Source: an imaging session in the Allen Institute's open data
# Three beats per picture: inhibitory neurons of visual cortex in a mouse that sits, runs and guesses

A picture appears for a quarter of a second and then the screen goes grey. In the mouse described here, the inhibitory neurons of primary visual cortex answered three times: when the picture came on, when it went off, and again in the middle of the grey interval, when nothing had happened. Flash after flash, the three beats joined into a rhythm of four cycles per second.

The rhythm needed a stationary animal. More surprisingly, it depended on the picture. Three of eight photographs drove it strongly and the others weakly. Compared with the weakest, those three also pushed the inhibitory population in the direction opposite to running, quieting the cells that running excites and raising the few that it suppresses. The state of this circuit, usually credited to the animal's arousal, depended in part on what was on the screen.

## The circuit and the experiment

Cortical inhibition comes from several families of cells. From other work, parvalbumin (PV) cells inhibit the cell bodies of excitatory neurons and somatostatin (SST) cells inhibit their dendrites. VIP cells and SST cells inhibit each other, so more activity in inhibitory cells need not mean more inhibition of excitatory ones. Neurogliaform cells spread slow inhibition through the uppermost layers. In this mouse all the families could make the calcium indicator jGCaMP8s. They were seen together but not told apart, so every family name attached to a cell below is a guess.

The recording followed 532 inhibitory cells for an hour, at eight depths from 35 to 300 µm beneath one 400 µm square of cortex, roughly layers 1 to 3. Activity is given as percentage change in fluorescence (ΔF/F). Each cell was sampled 9.5 times a second, but at varying moments relative to the flashes, so averages resolve much finer timing. The most picture-selective cells began to respond about 40 ms after picture onset.

The mouse, a male of four and a half months, was in training to detect changes among natural pictures. One picture flashed every 0.75 s until another replaced it, and a prompt lick then earned water. The mouse caught 90 of 101 changes, typically in about 0.38 s. It was also impulsive. It began a bout of licking about every 3.6 s, and after a pause of three seconds it licked at 38% of unchanged flashes. Early licks postpone the change, so each picture stayed for a long series of repeats, a median of 37. The mouse sat still on its running disc for 71% of flashes and ran for 17%, at about 7 cm/s.

## 1. At rest the inhibitory network rings at 4 Hz

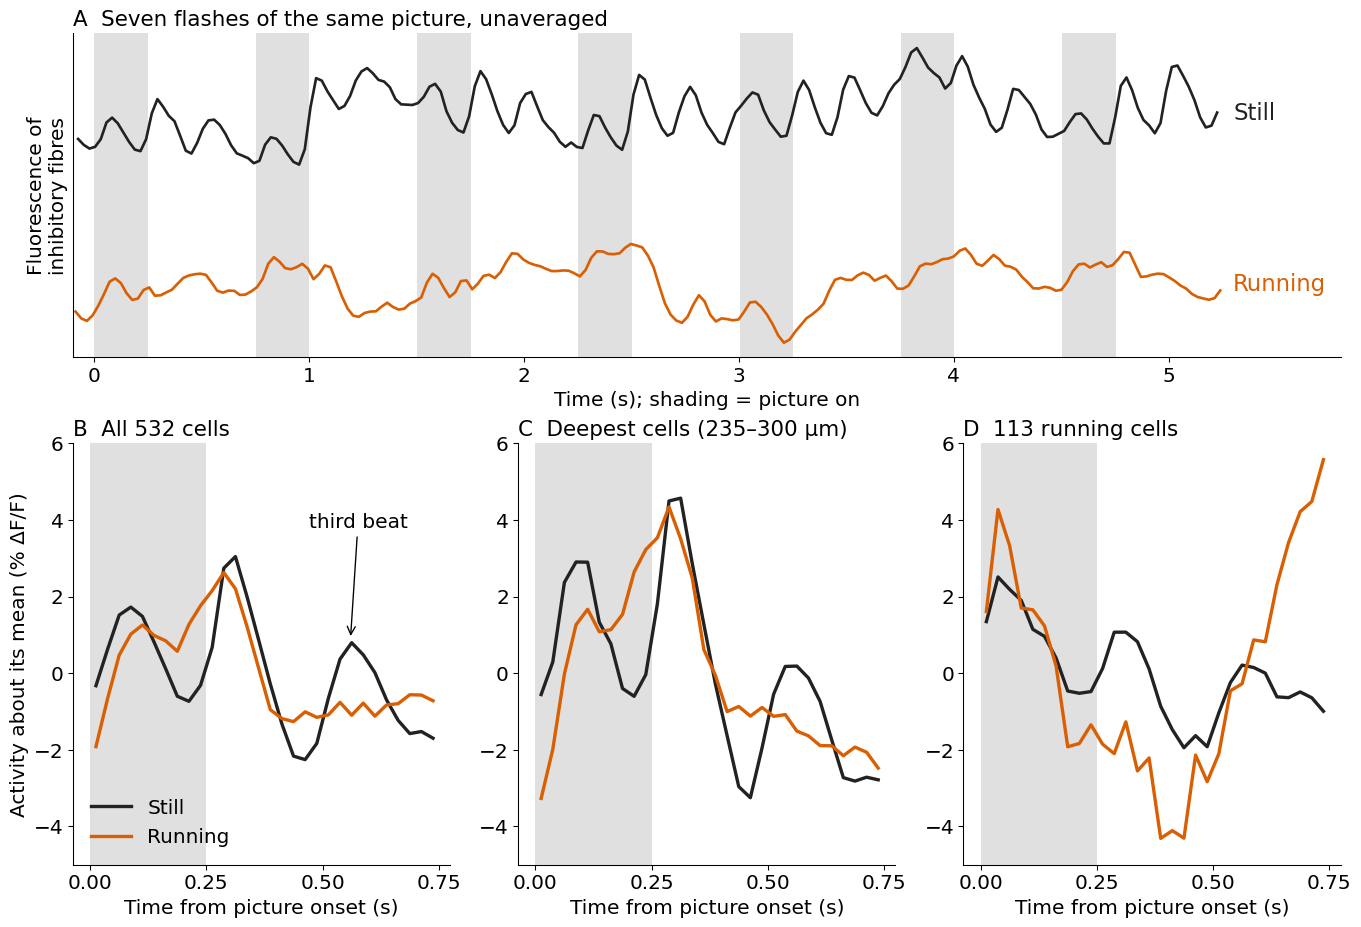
When the mouse was still and not licking, population activity peaked 0.08, 0.31 and 0.56 s after picture onset (panel B above). The first two peaks can be read as responses to the picture's arrival and departure. The third coincides with no event. It stood 2.0 ± 0.2% ΔF/F above the activity on either side, in a cycle that spanned only about 5% from trough to peak. In the mesh of inhibitory fibres between the cells, the rhythm could be seen without any averaging of flashes (panel A).

The third beat was detectable in 72% of cells, and in at least 58% at every depth. That fraction is uncertain, because light from the rhythmic fibres leaks into the cells' signals. It fell to 44% when the surrounding glow was subtracted in full, and to 20% when it was deliberately over-subtracted. The network's rhythm itself is secure, and was just as large when the disc was motionless.

Running all but abolished the third beat. Its average size fell to −0.1 ± 0.1%, and only 2% of cells still showed it, although one picture kept a small, earlier bump of about 1% near 0.48 s. The cells had not become unresponsive. Among the deepest cells, the share excited by the flash rose from 47% to 84%, and their separate onset and offset peaks merged into one sustained response (panel C).

Mouse visual cortex is known to produce 3–5 Hz oscillations after visual stimuli (Einstein and colleagues, 2017). They have been tied to the loop between thalamus and cortex (Nestvogel and McCormick, 2022), and similar ones near 5 Hz grow with familiarity (Gao and colleagues, 2021). The likeliest reading is that this task happens to strike that resonance. Picture onset and offset are 250 ms apart and the whole cycle lasts three times 250 ms, so two pushes in every three arrive on the beat and the circuit supplies the missing one. A single delayed rebound after each picture would look the same, however. The rhythm was not seen in the 20 s without pictures before and after the task, and its exact frequency is probably imposed by the screen. Running suppressed it more than in earlier reports, in which visually evoked oscillations persisted in moving or aroused mice.

## 2. Running recruits most cells, and one group ramps up between flashes

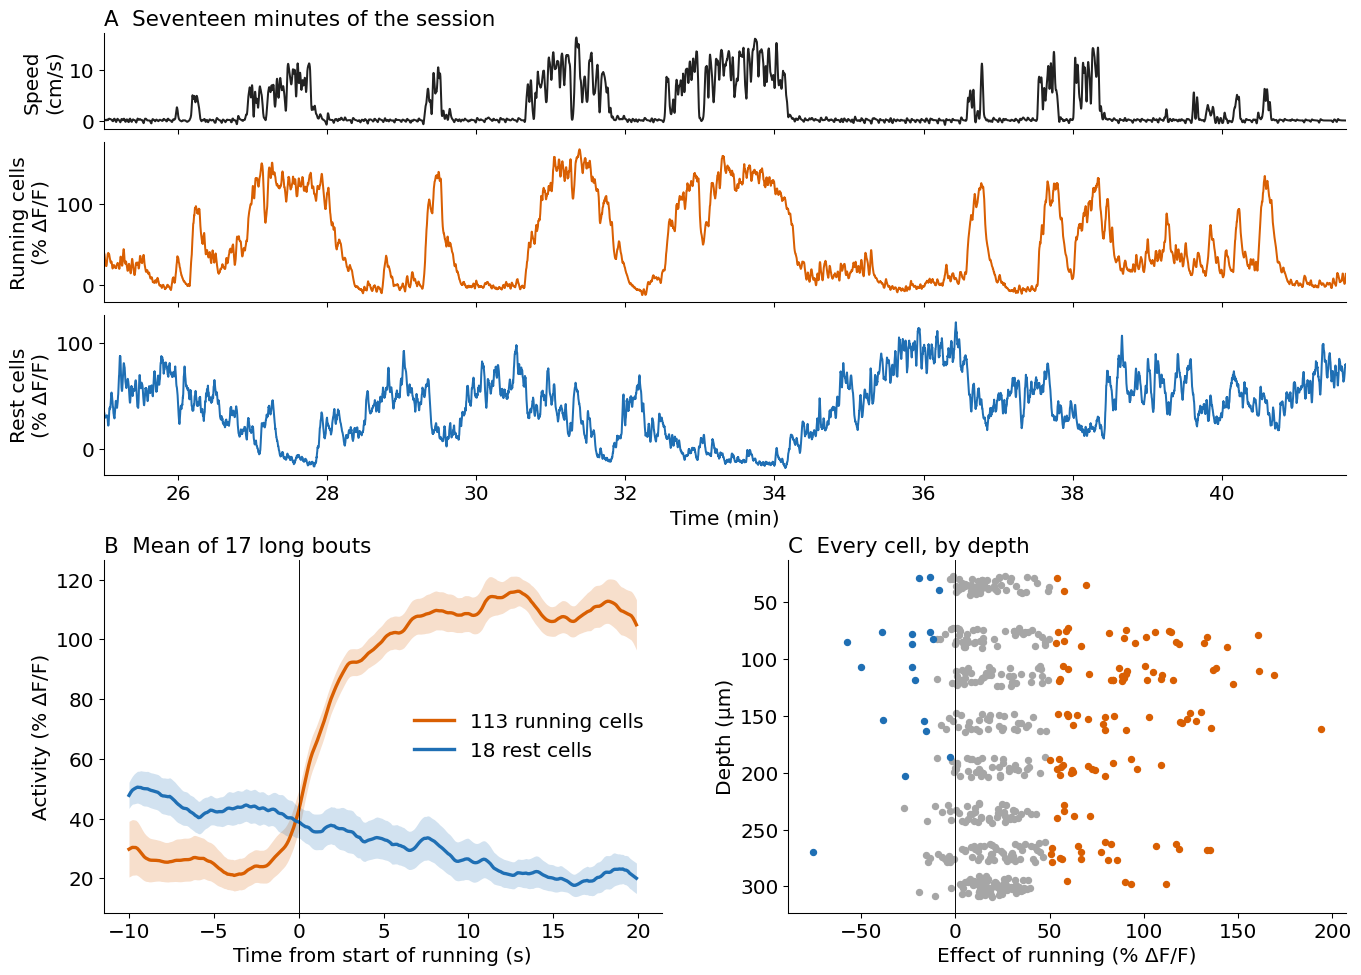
Running raised activity in 447 cells (84%), by a median of 28% ΔF/F. Each cell's effect was stable, correlating at 0.94 between the two half-hours. One population-wide pattern, which tracked speed (correlation 0.72), carried 39% of all the flash-to-flash variance. Broad recruitment of inhibitory cells by running during visual stimulation is already known (Pakan and colleagues, 2016).

The 113 cells that gained more than 50% ΔF/F are called running cells here, although they are the upper end of a continuum. They averaged 13% at rest and 109% during running, and covered half of that rise about 1.2 s into a bout. They made up 31% of cells between 81 and 195 µm, but only 5% in both the shallowest and the deepest plane.

Running also changed their timing. In a running mouse they fell during each picture and climbed through the grey interval, peaking as the next picture arrived (first figure, panel D). This climb was present in 81% of the group and measured 9.4% ΔF/F, about a quarter of which was a slower rise continuing from flash to flash. At rest it measured only 1.0%. Depth mattered for the sign of the visual response too. At rest, flashes suppressed 37% and excited 14% of cells in the top 115 µm, whereas from 235 µm down they suppressed 12% and excited 47%.

VIP cells are known to ramp up between familiar pictures in this task and to be suppressed when the picture appears (Garrett and colleagues, 2020). The running cells are therefore probably rich in VIP cells. Their ramp need not be a prediction. A steady drive from arousal, interrupted by inhibition at each flash, would give the same shape, and would explain why the ramp nearly vanishes at rest.

## 3. A few cells wind down slowly during running

Running lowered activity in 39 cells, spread across all depths. In 18 of them, called rest cells here, the cell body dimmed in absolute terms while the surrounding tissue typically brightened. They fell from 48% ΔF/F at rest to 18% during running. All but one lay in the top 195 µm, partly because deeper tissue brightened about twice as much with running, which hides dimming.

The rest cells were not a mirror image of the running cells, because they were far slower. They reflected the running of roughly the past 16 s, against about 5 s for the deep suppressed cells, 3 s for running cells and half a second for the other excited cells. They sank gradually through a bout and, after long ones, took tens of seconds to recover (second figure, panels A and B). Slow optical changes, such as those from blood flow, could mimic this, and all the tissue did show a slow dimming component of about 8%. In rest cells it was 26%, while their nearest neighbours, about 22 µm away, showed only the ordinary 8%.

Rest cells also carried the rhythm especially well. Their third beat was 3.8%, against 1.1% in running cells. And cells within each group fluctuated together. With the effects of picture, running and licking set aside, pairs of cells at different depths correlated at 0.42 among rest cells and 0.40 among running cells, but at 0.03 between the groups. The average pair correlated at 0.21, almost regardless of distance across the field. Fully subtracting the surrounding glow roughly halved these values. The two intermingled groups probably receive different inputs.

Bugeon and colleagues (2022), who identified cells by gene expression, found that PV basket cells and certain SST, neurogliaform and VIP subtypes prefer resting, oscillatory states. They also found that subtypes excited by running lock least to the oscillation. The rest cells may belong to those resting subtypes. Their slowness suggests a neuromodulator that accumulates during running, although slow clearance of calcium could contribute.

## 4. The picture decides how strongly the circuit rings

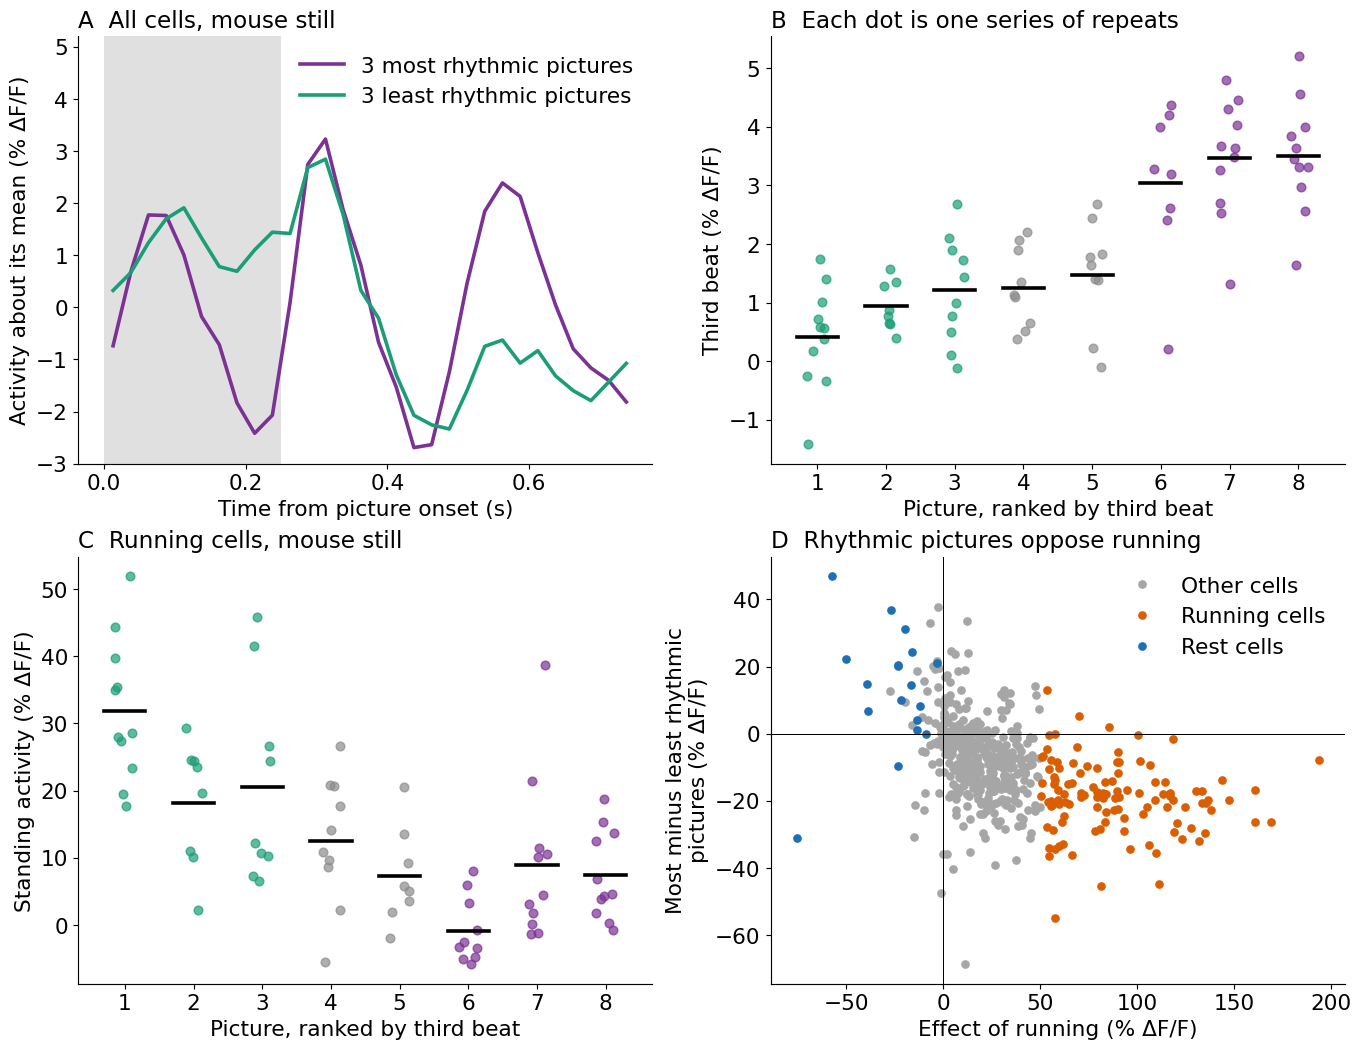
In the still mouse, the third beat ranged from 0.5% ΔF/F for the weakest picture to 3.6% for the strongest. Three pictures gave 2.9–3.6% and the other five gave 0.5–1.7%. Across 77 series of repeats, picture identity explained 65% of the variation in the beat, where chance would give 9%. The pictures' strengths correlated at 0.91 between the two halves of the session.

The circuit switched quickly. On the 12 occasions when a strongly rhythmic picture replaced a weak one in a stationary mouse, the beat rose from about 0.5% to 5.4% by the second flash. On the 13 opposite changes it dropped from about 3.1% to 1.2%. The mouse did not detectably run, lick or fidget more with some pictures than with others.

The two kinds of picture evoked onset and offset peaks of similar height. They differed in what came between (panel A). With rhythmic pictures, activity collapsed about 0.2 s after onset, while the picture was still on the screen. With the weakest it was sustained.

A picture that gives a brief burst followed by a deep lull may set up a rebound, whereas one that keeps driving the circuit damps it, as running does. Familiarity-related oscillations are known to be specific to the spatial frequency of a stimulus (discussed by Gao and colleagues, 2021). The photographs were unavailable, so the responsible feature is unknown. It may lie only in the part of each picture that this patch of cortex sees.

## 5. Each picture sets a standing level of activity

In 87% of cells (49% with the surrounding glow fully subtracted), the average activity over a whole series of repeats depended on which picture was being shown, even with the mouse at rest.

These standing levels were organised partly along the same axis as running. Running cells sat at 24% ΔF/F under the three least rhythmic pictures and at 5% under the three most rhythmic (third figure, panel C). That difference is about a fifth of the effect of running itself. Rest cells moved the other way, from 38% to 52%. In all, rhythmic pictures lowered 342 cells and raised 56. The more running excited a cell, the more those pictures tended to lower it (rank correlation −0.52, or −0.31 after allowing for each cell's overall range; panel D).

The link between rhythm and standing level is loose, and rests on only eight pictures. The two middle-ranking pictures, which rang weakly, held the running cells about as low as the two strongest did. And at moments when the running cells were about equally active, the rhythmic pictures still gave a beat of 3.4% and the weak ones 0.9%.

Activity in the grey interval alone identified which picture was being repeated on 99% of flashes, in series not used to learn the patterns. A readout learned at rest was 98% correct during running. The pattern lagged behind events, however. On the first flash of a new picture, the standing levels still indicated the old picture 84% of the time, while the increments evoked by that flash already indicated the new one 82% of the time. The levels caught up by the third flash. Calcium lingering from earlier flashes could account for both the pattern and its lag, so neither is evidence of sustained firing or of a memory.

One guess is that visual input and arousal act on the same mutually inhibitory populations, so that a picture can tip the balance that running normally tips. A single episode hints that the flashes hold the network down. When they ended, with the mouse stationary but still licking, mean activity rose from its usual resting 11% to 45%, as high as during running. Surprise could also explain this, since activity before the task was only 19%.

## 6. A wave of inhibitory activity precedes the mouse's guesses

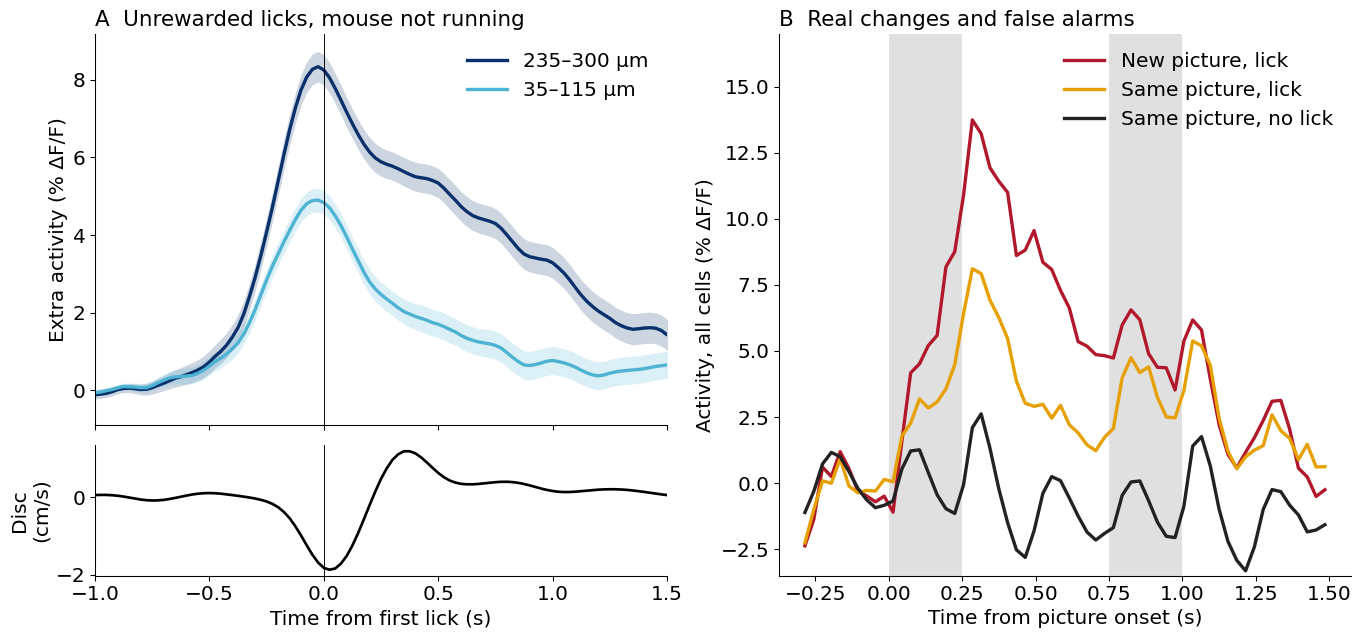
The mouse's impulsiveness separates the act of responding from the sight of a change. Before 485 unrewarded bouts of licking, made with the picture unchanged and the mouse not running, 82% of cells increased their activity (62% with the surrounding glow fully subtracted). The wave reached half height 0.25 s before the tongue touched the spout and peaked at about the moment of contact, at 6.5% ΔF/F. That is larger than the whole average response to a repeated picture. It grew with depth, from 3.6% in the top plane to nearly 9% in the lowest two, although much of that gradient came from the surrounding fibres.

The mouse also jerked the disc backwards as it licked, but the jerk reached half height 0.15 s after the neural wave did, and their sizes were unrelated. Jerks without licks came with a wave of only 2.5%. The rhythm briefly vanished with the wave: the third beat was zero on a flash that drew a false alarm and had recovered two flashes later. Licking as such was compatible with the rhythm, which stood at 2.5% while the mouse drank its reward.

A changed picture excited 69% of cells more than the same picture did when repeated. The population response averaged 8.1% for detected changes and 0.7% for ignored repeats. But false alarms with similar reaction times gave 4.6% (panel B), and the cells most excited by changes tended to be those most excited before guesses (correlation 0.66). In the stationary mouse, about half of the apparent change signal can therefore occur with no change at all. The rest probably reflects fresh, unadapted visual input. Missed changes still gave 6.6 ± 2.0%, which argues against a purely motor account, though there were only 11.

The wave probably reflects a signal that accompanies the start of an action, arriving from other cortical areas or from neuromodulatory centres. Facial or eye movements before the lick could contribute. Nothing here shows that the wave causes the decision.

## 7. The mouse detects changes while its cortex rings

Slow oscillations are often taken as a sign of disengagement, and a similar one has been reported to weaken visual responses (Einstein and colleagues, 2017). Here the rhythm carried no measurable behavioural cost. The stationary mouse caught 32 of 36 changes that followed strong third beats and 33 of 36 that followed weak or absent ones, with reaction times of 0.41 and 0.38 s. When running it caught 22 of 25. These counts could hide a modest effect, and frequent guessing inflates all of them.

The inhibitory cells' brief responses were somewhat less informative at rest. The increment evoked by a single repeated flash identified the picture 58% of the time in the still mouse and 75% in the running one, against 12.5% by chance. Behaviour may be spared because changes evoke far larger responses. On the flash that brought a detected change, the third beat fell from 2.1% to 0.3%, and it was back on the next. That gap cannot explain detection, since the beat was due after the typical lick and vanished on false alarms too.

## What this session adds

In this one mouse, the inhibitory network moved between two extremes. At one it rang at 4 Hz and a small, slow group of cells was at its most active. At the other it gave sustained responses while VIP-like cells ramped towards each flash. Running pushed it firmly towards the second, the start of a bout of licking interrupted the rhythm for about a second, and the picture on the screen biased the balance for as long as it kept repeating. Pupil size was not available, so pictures may have acted partly through changes in arousal that left no trace in movement. Whether training created the rhythm, and whether the same pictures would evoke it in another animal, cannot be told from one session.

